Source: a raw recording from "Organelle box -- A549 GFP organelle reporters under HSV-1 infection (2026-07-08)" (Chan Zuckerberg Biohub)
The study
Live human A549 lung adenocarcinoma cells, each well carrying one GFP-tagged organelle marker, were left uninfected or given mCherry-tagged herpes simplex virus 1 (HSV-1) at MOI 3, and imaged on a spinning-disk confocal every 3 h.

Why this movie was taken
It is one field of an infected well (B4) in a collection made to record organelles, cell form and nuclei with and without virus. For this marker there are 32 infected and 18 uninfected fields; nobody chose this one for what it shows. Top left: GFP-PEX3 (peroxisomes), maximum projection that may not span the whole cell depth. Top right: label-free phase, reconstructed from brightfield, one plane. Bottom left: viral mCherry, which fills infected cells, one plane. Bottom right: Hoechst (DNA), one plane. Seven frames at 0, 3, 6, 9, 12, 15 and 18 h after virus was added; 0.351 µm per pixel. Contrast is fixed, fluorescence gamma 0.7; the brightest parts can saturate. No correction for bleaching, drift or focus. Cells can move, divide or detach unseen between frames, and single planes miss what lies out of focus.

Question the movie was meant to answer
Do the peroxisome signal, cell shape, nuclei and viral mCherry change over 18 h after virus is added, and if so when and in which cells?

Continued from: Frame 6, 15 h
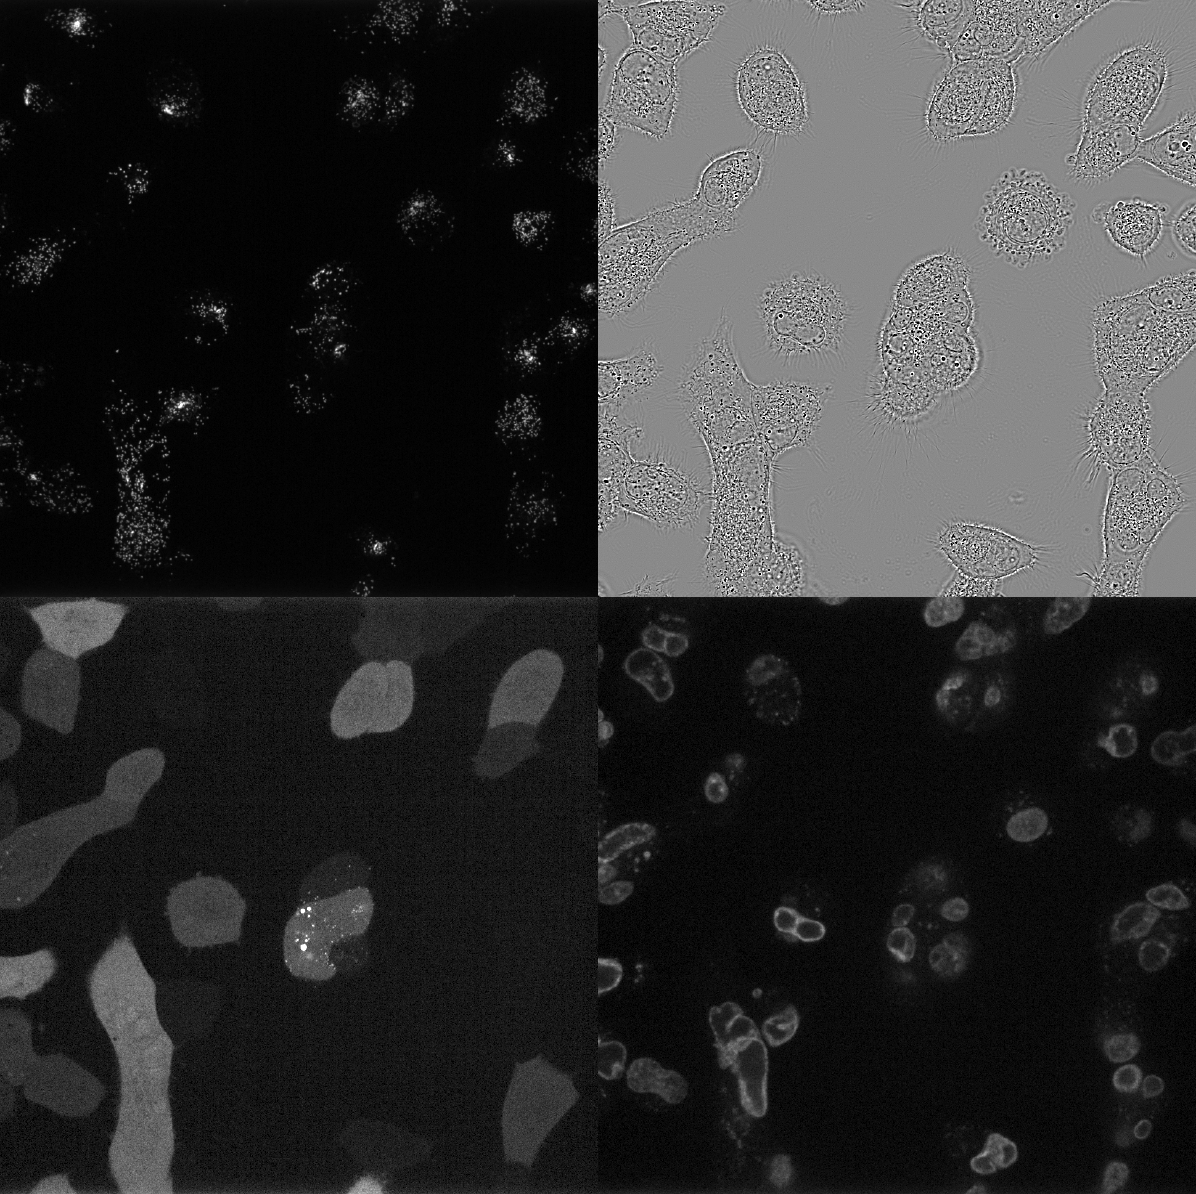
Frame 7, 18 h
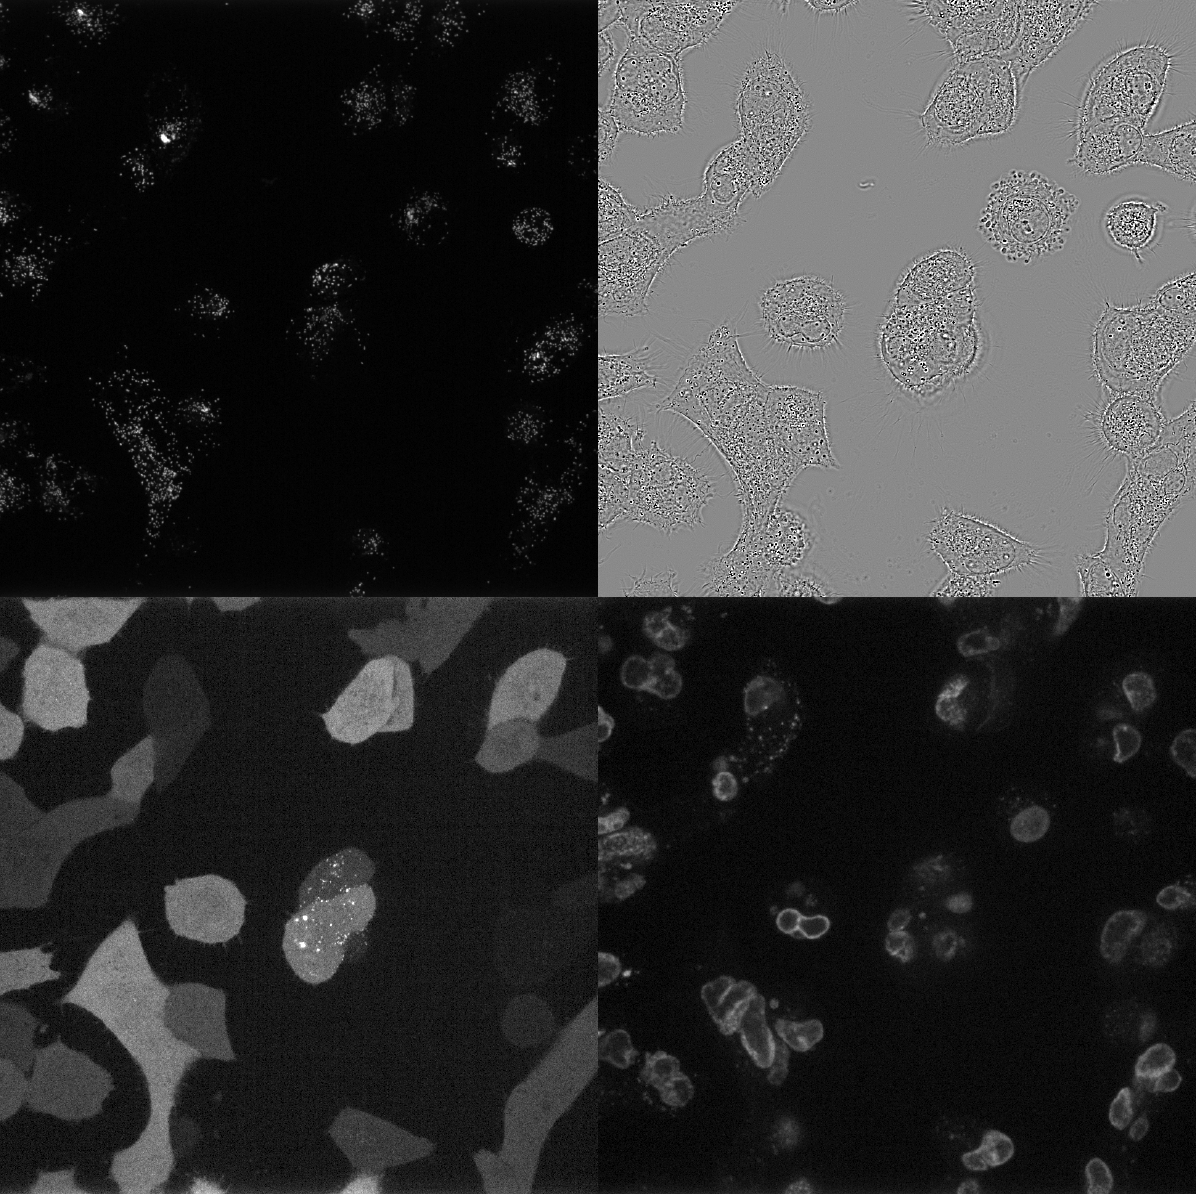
Viral gene expression is still rising and reaching more cells. mCherry has climbed in most positive cells, and the column's right neighbour and the upper-left oval cell, near background at 15 h, are now clearly positive. The edge cell that was brightest at 9 h has levelled off. Late entry, slow expression or spread from neighbours could explain the later cells.

The probable syncytium has spread at its top and narrowed below; even mCherry and clustered nuclei still support fusion, but its right neighbour keeps a sharp mCherry step, so their cytoplasms have not freely mixed. In the upper pair the member that was dimmer at 12 h is now the brighter, across a clearer seam, which argues against mixing there. In the central group, the upper cell has brightened and gained puncta, possibly reporter in endosomes or lysosomes.

The isolated cell left of that group keeps two crisp chromatin rings. The blebbed cell right of centre remains reporter-negative with a filled nucleus, while another reporter-negative cell has rounded tightly, so mCherry does not account for all rounding. Peroxisomes redistribute with cell shape, and PEX3 signal per nucleus has dropped to about 40% of its 0 h level, against 70–95% in uninfected wells. It has also fallen by a third since 12 h in the spread syncytium, so rounding out of the projected depth is not a full explanation; reduced PEX3 synthesis under viral host shutoff or peroxisome loss could contribute.

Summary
HSV-1 reprograms A549 cells by expressing its genes and copying its DNA in the nucleus. At 0–3 h the cells were spread, motile and dividing, with no detectable mCherry. By 6 h several had retracted onto fibres and the sheet was opening, still without reporter. mCherry first appeared at 9 h, clearly in two cells and faintly in at least two more, reached about seventeen by 12 h and kept rising through 18 h, at very unequal levels. Differences in viral dose and entry time probably explain much of this stagger, although spread between cells is possible. From 12 h, and widely by 15 h, DNA formed thin rims around dark interiors, probably because viral replication compartments pushed chromatin outward. One group of cells became a probable syncytium. Retraction was not one-way: the syncytium and its right neighbour later respread in part. Peroxisomes stayed punctate, clustering in compact cells and dispersing through the syncytium, while their PEX3 signal fell steadily.

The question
Largely answered. mCherry clearly changes: absent through 6 h, visible at 9 h, then brighter and in most cells by 18 h. Nuclei change too, with chromatin rims common at 15 and 18 h, mainly in mCherry-positive cells but also in some without clear reporter; three uninfected fields show no such hollow nuclei at 18 h. Lobing at 0 h is pre-existing. Cell shape changes from 6 h: covered area falls from about 80% at 3 h to about 50% at 15–18 h, while uninfected fields stay covered or fill in. Two other infected fields also lose cover, so retraction goes with the infected wells, although it precedes the reporter and includes cells that stay negative. PEX3 signal per nucleus falls to about 40% by 18 h (38–46% in two other infected fields, 72–94% in three uninfected ones). Bleaching common to all wells cannot explain that; lost PEX3, fewer peroxisomes, or rounded cells exceeding the projected depth could. No peroxisome increase was seen, unlike an earlier report for HSV-1 [PMC9366835].

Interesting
1. Retraction preceded detectable mCherry (6 versus 9 h) and did not occur in uninfected fields. Early viral action could weaken adhesion before the reporter matures: in fibroblasts, vhs lowers integrin adhesion gene expression within 8 h [PMC7925104]. The order is certain; the mechanism is not, and the inoculum may contribute. Compare UV-inactivated and vhs-null virus, and stain for ICP4.

2. A probable syncytium coexists with neighbours that keep sharp mCherry boundaries (12–18 h). Fusion may be limited to certain contacts or infection stages. Confidence is moderate. Test by photobleaching one end, membrane staining, or mixing cells with two dyes.

3. PEX3 signal falls from 6 h, before mCherry is detectable, and in reporter-negative as well as positive cells. Host shutoff or peroxisome turnover are both possible. Confidence in the fall is good, in its cause low. Test with full-depth stacks, a second peroxisome marker such as catalase or PMP70, and PEX3 immunoblots.

4. The upper cell with condensed, scattered DNA at 6 h seems to become one spread cell with a single nucleus at 9 h. Mitosis may have failed; in other work HSV-1 ICP0 disrupts centromeres and blocks segregation [PMC3447814]. Confidence is low: a daughter could have moved away, and scattered mitotic DNA and cytoplasmic Hoechst spots also occur in uninfected cells. Image every few minutes with labelled histone, comparing ICP0-null virus.

